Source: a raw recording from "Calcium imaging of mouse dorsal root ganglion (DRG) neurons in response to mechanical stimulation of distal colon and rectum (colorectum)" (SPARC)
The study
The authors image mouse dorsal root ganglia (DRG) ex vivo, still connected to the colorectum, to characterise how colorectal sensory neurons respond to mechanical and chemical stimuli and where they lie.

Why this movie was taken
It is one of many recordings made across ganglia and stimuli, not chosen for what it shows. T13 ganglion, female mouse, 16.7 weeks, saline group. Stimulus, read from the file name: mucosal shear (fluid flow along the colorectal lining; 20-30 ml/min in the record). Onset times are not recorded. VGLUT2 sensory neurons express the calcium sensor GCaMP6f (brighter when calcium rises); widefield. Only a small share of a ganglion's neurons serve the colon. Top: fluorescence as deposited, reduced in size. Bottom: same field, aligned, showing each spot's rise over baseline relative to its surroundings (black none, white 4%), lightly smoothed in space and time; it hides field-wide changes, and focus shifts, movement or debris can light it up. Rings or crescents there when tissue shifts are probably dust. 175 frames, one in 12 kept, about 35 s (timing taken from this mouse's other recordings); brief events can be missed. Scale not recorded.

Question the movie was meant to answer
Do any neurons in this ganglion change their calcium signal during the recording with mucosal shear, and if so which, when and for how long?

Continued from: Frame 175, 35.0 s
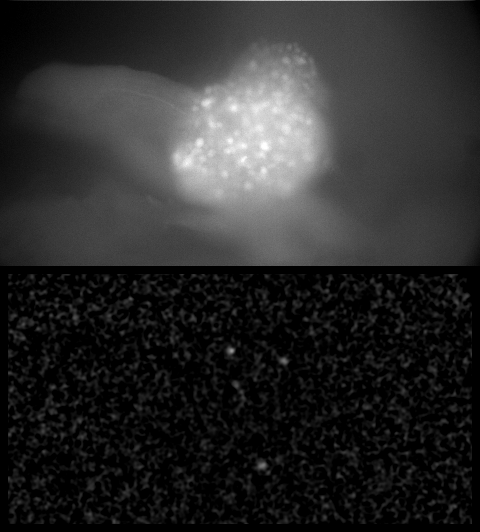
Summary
Each sensory neuron in this T13 ganglion sends an axon toward the periphery and the spinal cord. Spikes that invade the soma open calcium channels and brighten GCaMP6f; pumps, buffers and stores then clear the calcium. Most visible somata showed no detectable change. A neuron near the base of the narrower lobe gave brief transients of similar height at about 4.1, 19.5, 23.3, 26.1 and 34.8 s, all at one spot. A second neuron, near the middle of the ganglion, began rising at about 12.3 s, reached the top of the map's range by 14.9 s and stayed raised with dips, declining late without reaching baseline. It could lose half its signal in under two seconds, so repeated spiking is likelier than one slowly cleared load. A third candidate, on the nerve-side margin, rose from about 21 s, dipped, then climbed to a plateau. A fourth, at the margin farthest from the lobe, rose from about 26.8 s and persisted; it is probably an out-of-focus soma. A faint cell in the main body probably fired sparsely near 2.7, 7.6, 10.3, 13.5 and 17.3 s.

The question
Partly answered. Yes, at least two neurons change their calcium signal: the second neuron for more than 22 s, from about 12.3 s to the recording's end (absent at 7.8 s, strong at 18.9 and 28.0 s, weaker at 35.0 s), and the lobe-base neuron in transients of about a second, the last cut off. The fourth is probable from 26.8 s to the end, the third less certain from 21 s, the faint sparse cell least certain. Shear is not shown to be the cause: flow onset is unknown, there is no no-flow comparison, and nothing here shows that these neurons serve the colon. Other recordings of this ganglion argue against specificity. The lobe-base cell fires similar brief transients with distension and with shear. The second neuron has sustained bouts in two distension recordings, one at a different focus, and none in a shear recording at that second focus.

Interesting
First, neurons in one ganglion signal on different time courses, about a second in one cell and over 20 s in another. The short events look like background discharge, since they recur whatever the stimulus. The long bout could be an afferent sensitive to gut deformation, or a spontaneous bout. In other work, mouse splanchnic nerves lack afferents that answer both stretch and mucosal stroking, and mucosal afferents are rare there (PMC6288476), so a cell active with both stimuli is at least as likely spontaneous. Repeated timed flow steps with no-flow controls, and retrograde labelling from the colon, would test it.

Second, the second neuron's late decline comes in weakening crests a little under three seconds apart. Grouped spikes would do this; in other work GCaMP6f in such somata returns to baseline in 1–2 s and summates above about 0.5 Hz (PMC6513768). Confidence is moderate, because only three crests are seen. Soma recording during imaging would test it.

Third, the longer-lasting signals begin in succession, near 12.3, 21 and 26.8 s. This could mean progressive recruitment by flow, or chance. Confidence is low. Graded flow, repeat trials and a calcium-insensitive reference fluorophore would help. The curved line beside the second neuron follows a dust ring as the tissue slides, so it is not evidence of axonal calcium.

